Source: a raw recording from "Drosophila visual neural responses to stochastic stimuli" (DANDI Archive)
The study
The authors alter ion channel expression in single cell types of the fly motion-detection circuit and ask how the timing of their signals affects the speed tuning of the direction-selective T4 (light edges) and T5 (dark edges) cells. Tm3 is one of the excitatory inputs to T4.

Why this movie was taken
It is one of many recordings comparing manipulated flies with genetic controls, not chosen for what it shows. A living female fly overexpresses the potassium channel slowpoke in Tm3. T4 and T5 neurons in the optic lobe carry GCaMP6f (brighter when calcium rises). Left: fluorescence, fixed contrast. Right: dF/F against each pixel's 25th percentile in this clip, black -49.0% to white +448.4%. The clip covers 0 to 59.69 s, the start of a longer recording: 195 frames, each averaging 4 raw frames at a stated 13 Hz (the series header says 3 Hz, taken to be an error). Scale and orientation are unknown. The session used visual stimuli, but their content and times in this clip are not stored. Stripes or uniform flicker may be stray stimulus light. Frames appear already motion-corrected, which can leave black margins, jumps and false changes at edges; one raw frame was shifted back. Bleaching is uncorrected.

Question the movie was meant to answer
When and where, if at all, does calcium change in T4 and T5 neurons during a visual-stimulus session in a fly with altered Tm3?

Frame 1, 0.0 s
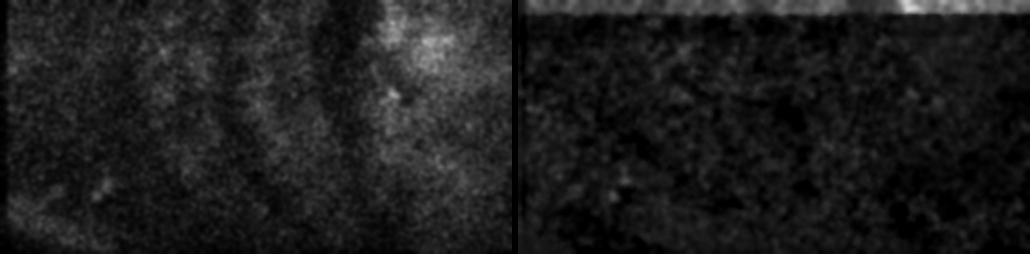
T4 and T5 neurons are the first strongly direction-selective cells in the fly's motion pathway. In other work, T4 dendrites sit in the innermost medulla layer and compute light-edge motion, T5 dendrites sit in the first lobula layer and compute dark-edge motion, and both send axons to four lobula plate layers, one per preferred direction. Tm3, with Mi1, gives T4 fast cholinergic excitation, which T4 compares with slower inputs from neighbouring points. Slowpoke is a calcium-activated potassium channel, so extra copies in Tm3 probably speed its repolarization and shorten its signal, which could shift the speed T4 prefers. T5 draws mainly on other Tm cells, making it a useful internal comparison. Tm3 is unlabelled here and can be judged only through its targets.

The T4/T5 arbors appear close to rest. GCaMP6f is dim throughout, and dF/F is low and grainy across the neuropil, with no layer or column clearly active. The broad bands separated by dark gaps probably reflect layered arbors, and the brightest patch may simply hold denser processes or more indicator, since its dF/F is not raised. A small spot near the opposite edge stands slightly above baseline, too little to call a response in one noisy frame. The bright dF/F strip at the margin is a motion-correction artefact, not calcium.

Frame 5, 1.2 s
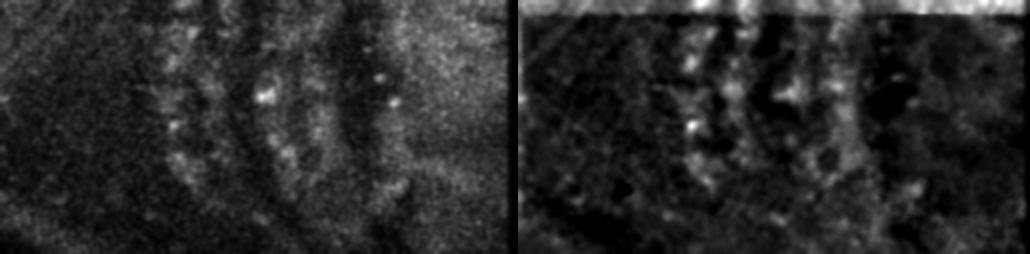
T4 and T5 axon terminals may be starting to load calcium, but the brain is also moving, so the rise cannot all be taken as activity. The broad bands have resolved into four narrow, beaded strips, probably the four lobula plate layers, with each bead a cluster of terminals. Their dF/F climbs gradually and most clearly from 0.6 s. The best candidate is one varicosity in the third strip, which brightens steadily in raw GCaMP6f too, as calcium entering through voltage-gated channels would make it do.

Against a purely neural reading, the gaps beside the strips fall below baseline and the lateral margins turn bright, as expected if tissue shifts sideways or in depth. All four strips also rise together, whereas motion in one direction should favour one layer; a shift, or broad visual drive, fits better. The sharpening of the layers, already clear at 0.3 s with little dF/F change, means the resting look at 0.0 s was partly blur or a different focal plane. Nothing yet separates T4 from T5 or reveals Tm3's effect.

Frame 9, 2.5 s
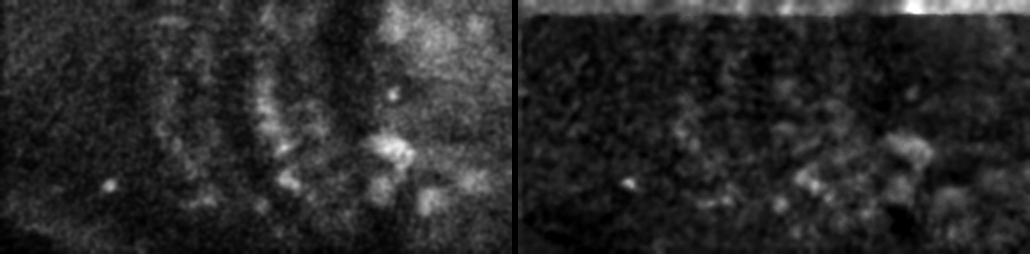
The lobula plate layers return toward their usual state as the brain settles, so the earlier rise probably owed more to displaced tissue than to calcium. All four strips lose dF/F together, sharply between 1.8 and 2.2 s, while the gaps that had fallen below baseline recover; falling calcium in the terminals would not refill the gaps. The third strip stays bright in raw GCaMP6f with little dF/F, so much of its brightness is its normal resting level. The varicosity I singled out at 1.2 s loses its dF/F by 2.5 s and now looks mostly like a displaced terminal.

Beside the fourth strip, a cluster of rounded patches brightens from 2.2 s, and by 2.5 s the largest has more than doubled, to a dF/F of about 110%. These may be T4/T5 processes or cell bodies loading calcium, but their outlines change and new patches appear, which suggests they are partly entering the focal plane. A separate small spot across the strips is equally ambiguous. No layer-specific response has emerged.

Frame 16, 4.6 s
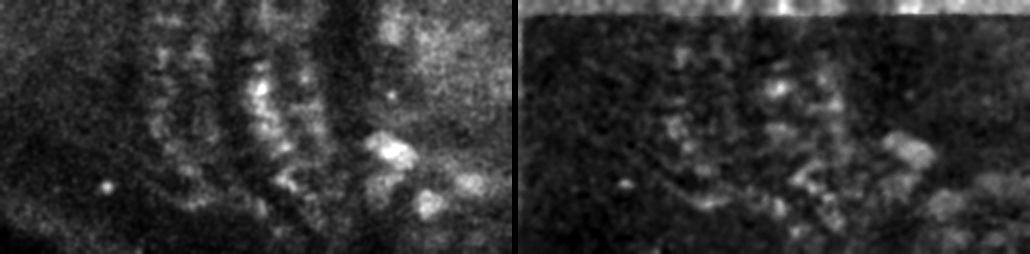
The T4/T5 terminals give their best hint yet of local calcium entry, though the brain had not settled as I suggested at 2.5 s. Between 2.8 and 3.1 s it lurches again: beads and rounded patches trade brightness within one frame, the field shifts sideways, and by 3.7 s much of the 2.5 s arrangement is back, as displacement would produce.

From 3.7 s one varicosity in the third lobula plate strip climbs in dF/F without moving much and is brightest at 4.6 s, while a forked process at the strips' end, probably a branching T4/T5 axon, holds nearly steady. That contrast favours calcium entering the terminal, perhaps through voltage-gated channels. However, beads in the fourth strip and, more weakly, the first two also rise at 4.6 s, so slow focal drift or broad drive remains possible. The largest rounded patch holds a dF/F near 150% from 3.7 s, a plateau more like a persistent plane change than a brief response.

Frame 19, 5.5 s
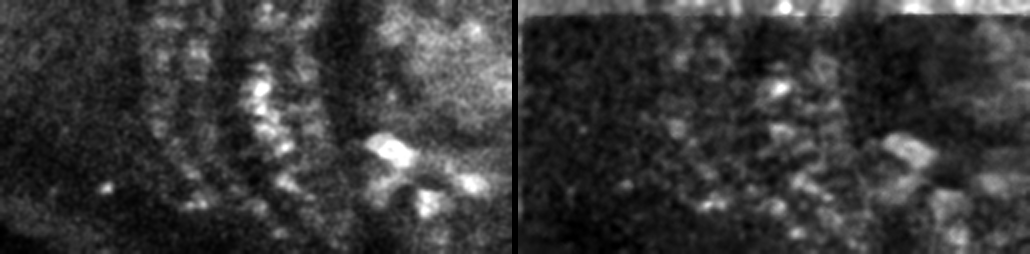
T4/T5 processes in all four lobula plate strips brighten together, so whatever is acting is broad rather than tuned to one direction. The third-strip varicosity leads, reaching a dF/F near 190% around 5.2 s and holding it at 5.5 s, but the first, second and fourth strips also climb, to about 65 to 100%. GCaMP6f usually decays within several hundred milliseconds, so if this is calcium, entry must be continuing, perhaps under tonic or repeated input. A slightly different focal plane would give the same plateau across layers, and the supposedly empty gap beside the fourth strip brightens a little too, which no terminal calcium would cause directly.

The forked process I called steady at 4.6 s closes into a ring-like shape at 4.9 s and reopens by 5.2 s, so small movements continue and that control is weaker than I claimed. The rounded patches stay bright, still without a discrete response. Beyond the dark gap, the diffuse neuropil, possibly lobula, rises at its far edge while its near side stays low. That could be T5 dendritic calcium, or T4 if this is the innermost medulla instead, but uneven tissue displacement is at least as likely.

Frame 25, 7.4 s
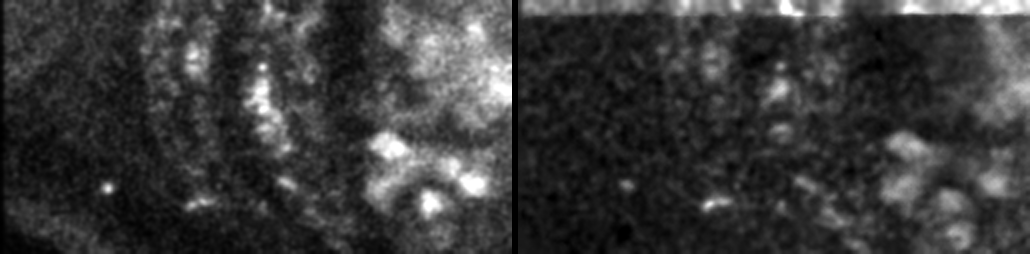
The diffuse neuropil beyond the dark gap now gives the clearest sustained rise of this interval. Its far edge continues the climb begun near 4.6 s and is strongest at 7.1 to 7.4 s in both raw GCaMP6f and dF/F, while its near side stays low. If this is lobula, T5 dendrites there may be loading calcium through cholinergic input. A ramp lasting nearly three seconds could equally be brighter tissue drifting into the plane. Drift has support: the largest rounded patch shrinks while its neighbours brighten and regroup around a dark centre.

The lobula plate strips no longer move together. The first and fourth fall back from 6.8 s, while in the second strip one varicosity is brightest at 7.1 and 7.4 s with little visible displacement, the top of a rise that began near 4.6 s. It is a candidate for calcium entry into a T4/T5 terminal, though a slow one. The third-strip varicosity stays raised, then softens at 7.4 s; a plateau of nearly 3 s suits tonic calcium or a changed plane better than one brief response. Tm3's influence remains unreadable.

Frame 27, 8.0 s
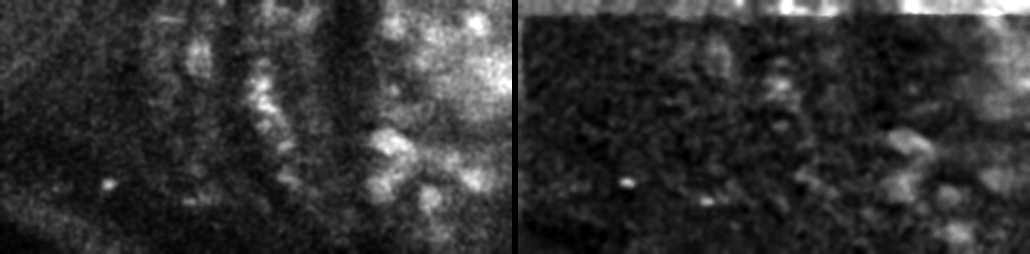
The T4/T5 terminals lose signal across the lobula plate, more plausibly because the tissue shifts in depth than because calcium is cleared everywhere at once. The second-strip varicosity I picked at 7.4 s dims and stretches by 8.0 s, and the third-strip one continues softening. A fall over about 0.6 s is compatible with GCaMP6f decay after calcium entry stops. However, the forked process at the strips' end breaks into points and nearly vanishes over the same period, and the rounded patches dim while the largest briefly joins its neighbour in a hook. The isolated small spot gains dF/F without brightening in raw fluorescence, as a slight displacement would produce.

The far edge of the diffuse neuropil, possibly lobula, stays raised while the strips fade. Sustained T5 dendritic calcium could explain that, but so could uneven drift. No direction layer responds as a unit, so Tm3's effect on T4 remains unreadable.

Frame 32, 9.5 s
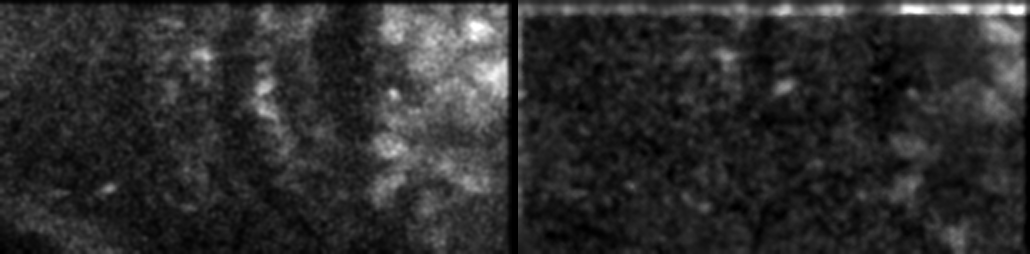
The T4/T5 processes drift back toward baseline, more probably because the tissue keeps moving in depth than because calcium is being cleared. The rounded patches beyond the dark gap lose dF/F gradually from about 8.3 s, and the hook formed by the largest one flattens and fades by 9.5 s. A decline lasting over a second is slow for GCaMP6f once calcium entry stops, although dwindling entry could stretch it. The changing outlines favour a plane shift, as does a small spot at the neuropil border that sharpens at 9.2 to 9.5 s while its neighbours fade. The isolated spot also stretches and loses its dF/F.

In the third lobula plate strip, the lower beads dim but one varicosity stays slightly raised, a weak candidate for residual terminal calcium. The second-strip varicosity shrinks to a point rather than disappearing, so its earlier dimming was partly reshaping. The far edge of the possible lobula softens but stays raised, leaving sustained T5 calcium possible but unproven. No layer acts as a unit.

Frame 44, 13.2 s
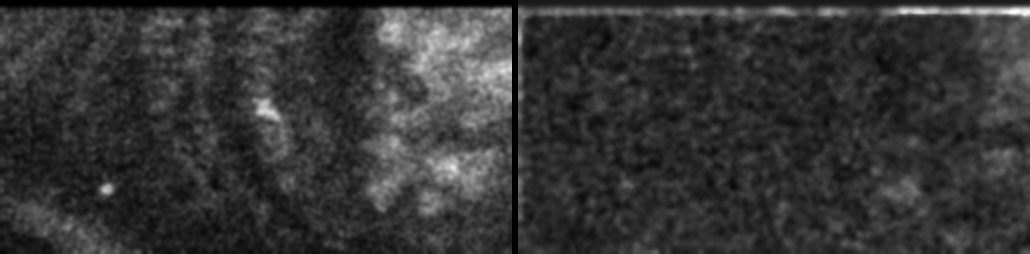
The T4/T5 arbors slide into another focal plane just as a visual stimulus probably begins. From about 9 s a diffuse glow spreads evenly over the whole field, empty tissue included, and levels off near 13 s. Other flies of this series show the same glow at the same time, and in some of them a short burst of calcium runs along a lobula plate layer, so it is probably stray light from a bright edge sweeping the screen. Here no burst travels along the strips.

The second- and third-strip varicosities instead keep losing signal and are almost flat by about 12 s, leaving one bright third-strip bead with little dF/F, probably resting GCaMP6f in a dense terminal. A fluorescent band at the margin beyond the strips grows steadily meanwhile, so tissue is moving in depth. Two patches in the possible lobula dim until about 11 s, then brighten again at 12 to 13 s as the glow completes. Cholinergic drive by the light edge could do this, but T5 should not prefer light edges, so either this neuropil includes T4 dendrites or drift explains it. Its far edge dims slowly yet remains raised at 13.2 s.

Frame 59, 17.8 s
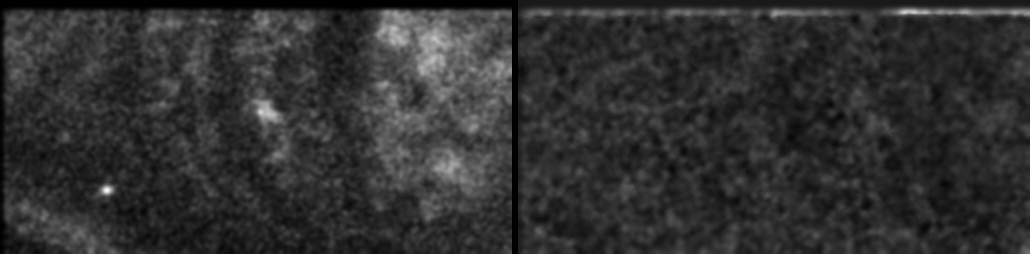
The T4/T5 arbors stay near resting calcium, with no response confined to a layer. The main change is a slow fade in the possible lobula: its far edge still carries some dF/F at 13.2 to 15.4 s, then falls close to baseline by 17.8 s as its bright raw patches soften. GCaMP6f would normally clear faster once calcium entry stopped, so this decline suggests slow focal drift or waning tonic input, with some bleaching possible. A single jolt near 15.1 s briefly sharpens the border spot and brightens the far edge, then passes, so it is movement.

In the third lobula plate strip, the bright varicosity and its trailing process persist with almost no dF/F, supporting resting indicator in a dense terminal. The isolated spot stretches, then becomes compact again, without a lasting dF/F rise, more like slight movement than calcium entry. The diffuse glow that I take for stimulus light holds level throughout. Direction-selective cells should be quiet while luminance is steady and nothing moves, so this silence is what T4/T5 would show with any Tm3, and says nothing about slowpoke.

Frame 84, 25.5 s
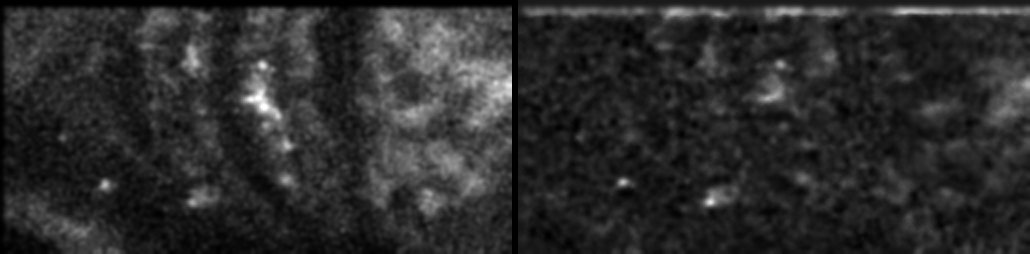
T4/T5 processes brighten while the screen probably darkens, the first rise here that fits a visual response. The diffuse glow starts to fall near 21 s, and other flies of this series, including a control, show T4/T5 calcium during the same fall, as expected of T5 meeting a dark edge. Here the beads at the strips' end near the forked process start at about 22.2 s and those further along at 23.4 to 24 s. In another fly a narrow calcium wave runs the same way along the strips at this time, so the order may be an edge crossing neighbouring receptive fields.

The upper third-strip varicosity reaches a dF/F near 100%, beads in the second and fourth strips join by 24.3 s, and the far edge of the possible lobula peaks about 25.5 s, perhaps T5 dendrites. A wholesale change of plane is less likely than in the first seconds: the margin band, the dark gap and the neuropil border hold steady. Yet single beads stay raised for about 3 s, longer than the roughly 1 s common in other flies, and the isolated spot shifts slightly, so some drift probably adds to it. Several strips respond, so no preferred direction can be read.

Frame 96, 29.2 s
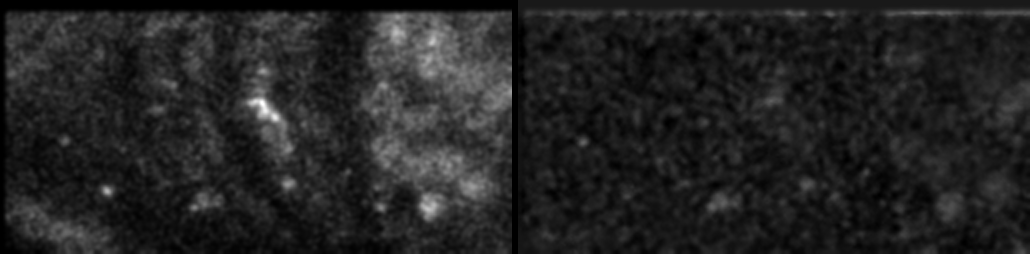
The T4/T5 terminals return toward baseline over nearly four seconds, as the falling glow reaches its minimum and the probable dark edge finishes crossing. Beads in the second and fourth lobula plate strips lose dF/F from about 26 s, and the forked process fades more slowly, becoming faint by 29.2 s. In the third strip the upper varicosity loses most of its dF/F by 29.2 s but keeps a bright core in raw GCaMP6f, consistent with a dense terminal at resting calcium.

In the possible lobula, the far edge dims from 26.2 s just as a rounded patch at the neuropil's end more than doubles in raw fluorescence. It is brightest near 27.7 s, with a dF/F of about 125%, and weakens by 29.2 s. A local cluster of T5 dendrites reached late by the dark edge would rise out of step with its neighbours like this, and the steady margin band and dark gap make a large plane change unlikely. Tissue tilting slightly through focus could still contribute, since the rise and fall take about three seconds. No layer responds as a unit, so nothing yet shows what Tm3 does here.

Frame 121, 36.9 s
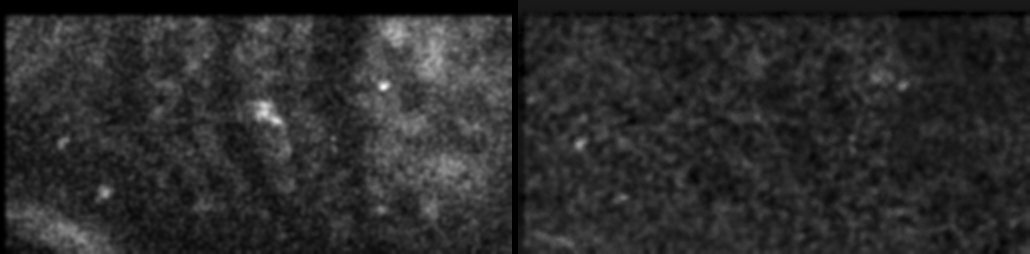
The T4/T5 arbors subside, then brighten briefly and weakly as the glow climbs again from about 32 s, probably a second light edge. Between 31.7 and 33.5 s the upper third-strip varicosity, the forked process and several patches in the possible lobula rise by roughly a third to nearly double, then fade while the light is still increasing. A jolt at 31.7 to 32.0 s, when a thin process appears across the strips, explains the start. The rise outlasts it by over a second, so a small calcium response remains possible; other flies of this series respond much more strongly during the same climb. The first, second and fourth strips do not join in.

The rounded patch at the neuropil's end has merged into its surroundings by 34.5 s. The margin band strengthens after 33 s, so slow drift in depth resumes. The border spot is brightest and most compact at 36.9 s, and the isolated spot gains dF/F at the same two moments as it, which suggests recurring displacement rather than T5 calcium. The third-strip varicosity ends bright with almost no dF/F. One weak, jolt-tainted rise cannot reveal Tm3's effect.

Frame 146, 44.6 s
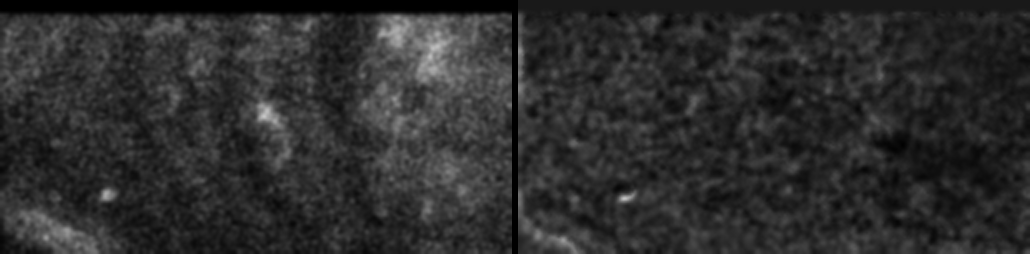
The T4/T5 arbors stay near resting calcium while the diffuse glow completes its climb and then holds level, as direction-selective cells should when nothing moves. None of the four lobula plate strips departs from baseline as a unit, and the third-strip varicosity keeps its core and trailing process with flat dF/F, again suggesting resting indicator.

The border spot does not simply fade. It dims by 37.2 s, returns near 39 s and again at 41.2 s, flashes most brightly at 44.3 s and is lost one frame later at 44.6 s. Repeated T5 calcium entry could brighten it, but GCaMP6f cannot clear within 0.3 s, and each return comes with a jolt of the whole field. At 44.0 to 44.3 s the neuropil along the dark gap gains dF/F and a thin process crosses the strips as well, all gone by 44.6 s. So the spot is a process swinging into focus, perhaps as head muscles push the brain. The isolated spot shows paired rises and dips in dF/F, as a small shift would produce, and the margin band keeps strengthening, a sign of slow drift. A quiet interval under steady light carries no information about altered Tm3.

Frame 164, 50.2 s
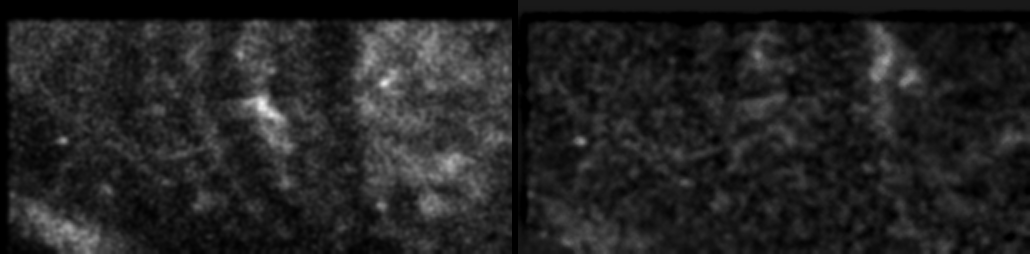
T4/T5 terminals of the third lobula plate strip brighten alone as the glow falls again, the closest thing to a layer-specific response so far. From 46.5 s the strip lengthens, and in undisturbed frames at 48.3 to 49.2 s its upper part is about half again brighter above background than under steady light, while the first, second and fourth strips do not change. A second dark edge driving one direction's terminals would do this. The displayed dF/F is only about 20% because the falling stray light hides part of the rise, and a slight change of depth that favours this dense terminal remains possible.

The brain also jolts, strongly at 47.7 to 48.0 s and again at 50.2 s. Both times a thin process, probably an axon crossing the strips, comes clear, the border spot sharpens, the isolated spot fades, and neuropil along the dark gap gains dF/F. All of it lapses together between the jolts, at 48.3 s, so it is movement rather than synchronous T5 input. The possible lobula otherwise stays quiet. Tm3's effect remains unreadable in one weak response.

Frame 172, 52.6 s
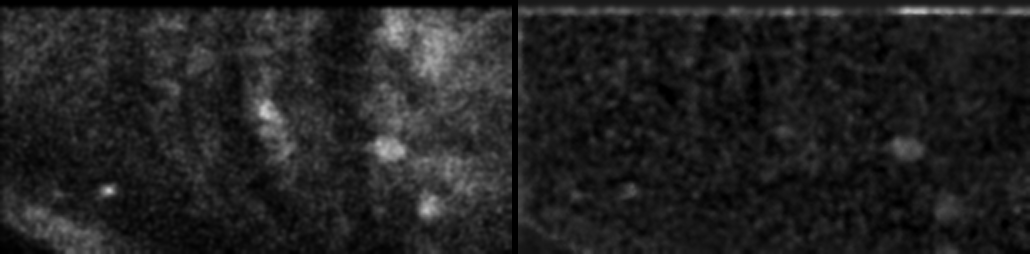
Two small clusters of neuropil processes, T5 dendrites if this is lobula, brighten just after the glow reaches its minimum, and they are better supported than most candidates because the brain revisits similar positions. The 50.2 s plane was not lasting: the crossing process and border spot weaken by 50.5 s, return together at 51.7 to 52.0 s with the dF/F along the dark gap, then recede by 52.3 s. Calcium would not reproduce that whole pattern, so brief brain movement, perhaps muscle-driven, fits better.

In the undisturbed frames between jolts, a rounded patch at the near edge appears from 50.8 s and nearly doubles above its level at 49 s, and the patch deeper in the neuropil does the same. Cholinergic input from cells that signal darkening could load T5 dendrites here as a dark edge finishes its crossing, and other flies of this series also respond during this fall in light. A small remaining depth difference could still contribute.

The third-strip terminal stays bright, with its lower part raised slightly later than its upper part had been. Only one strip takes part, so no comparison of directions, and no effect of Tm3, can be read.

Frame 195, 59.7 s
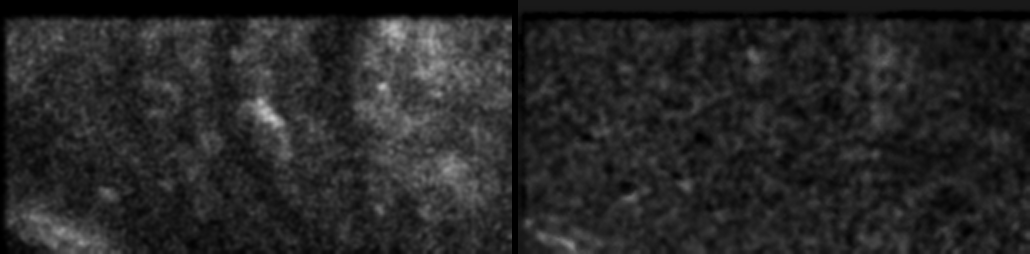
The two candidate clusters of T5 processes in the possible lobula fade over about six seconds while the glow stays low, as waning calcium entry or slow focal drift could explain. The brain now rocks rhythmically, entering the displaced view about every 1.85 s, so I compare like with like. In the settled view, the near-edge patch dims through 55.1 and 56.0 s and is almost gone by 58.5 s, when dF/F is nearly flat everywhere. In the displaced view, marked by the border spot, the deeper patch weakens from 53.8 to 57.2 to 59.7 s. Such slow fading would need dwindling cholinergic drive, since GCaMP6f clears faster once entry stops.

So regular a rhythm suggests muscle pumping in the head, and it accounts for the dF/F surge along the dark gap at 53.8 s, the crossing processes, and the isolated spot's sharp dF/F peak at 56.0 s without matching raw brightening.

From about 56 s the glow climbs once more, probably another light edge. The third-strip terminal's upper part rises slightly, but no burst travels along the strips as it does in another fly of this genotype at this time. The clip ends with Tm3's effect on T4 unreadable.

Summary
T4 dendrites in the medulla compute light-edge motion and T5 dendrites in the lobula compute dark-edge motion. In other work, their axons fill four lobula plate layers, one per preferred direction, and Tm3 is a fast cholinergic input to T4 (PMC7069908). Extra slowpoke probably shortens Tm3's signal. I take the four beaded strips as those layers and the neuropil beyond the dark gap as possible lobula, though it could be innermost medulla.

The arbors were dim at 0.0 s. From 0.6 to 8 s the brain moved repeatedly while all strips and rounded patches brightened, then faded slowly as the tissue drifted in depth. A diffuse glow, shared in timing with other flies and so probably stray stimulus light, rose at 9 to 13 s, fell at 21 to 27 s, rose at 32 to 38 s, fell at 45 to 50 s and rose again from 56 s. Strips and neuropil brightened during the first fall; the third strip, then two neuropil patches, brightened around the second. The first rise brought only a small patch rise, the second a weak brief one. Under steady light little changed. Jolts became rhythmic, about every 1.85 s, after 50 s.

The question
The movie answers this partly. Signals before 8 s precede any change in stimulus light and coincide with movement, so they are probably mostly not visual. The best candidates for evoked calcium are strip beads, the far neuropil edge and a patch at 22 to 28 s, the third strip at 48 to 49 s, and two patches near 52 s. All accompany or closely follow darkening, as T5 should. In the first fall the strip beads start from one end, and in the second the third strip peaks from the other, as opposite edge directions would give; in another fly calcium waves reverse the same way. Against a purely neural reading, responses last 2 to 3 s and some drift persists. T4 and T5 share layers and cannot be separated. Tm3's effect is unreadable: light-edge responses are weak here, but another fly of the same genotype responds strongly to both rises and falls, as does an Mi1-driver control, so this fly's plane or state may be the cause.

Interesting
1. Signals appear mainly when light falls, little when it rises. This could be T5 without effective T4 drive, or a poorly placed focal plane. I have moderate confidence in the dark-locked part and low confidence in any Tm3 link. Many flies, repeated light and dark edges and separate T4 and T5 labels would test it.

2. The brain rocks every 1.85 s late in the clip, and the border spot, crossing processes and gap-edge dF/F follow it. Head muscle pumping is most likely, with high confidence in movement and low in its source. Behaviour could also change visual gain: in hoverfly motion neurons an octopamine agonist alters contrast gain (PMC3411070). Test with behaviour video, a red reference marker and octopamine blockade.

3. One third-strip terminal keeps a bright core with almost no dF/F under steady light. It could be a dense terminal, have high indicator expression or hold steadily raised calcium. I am confident it persists, not why. A calcium-independent red marker and a z-stack would help.

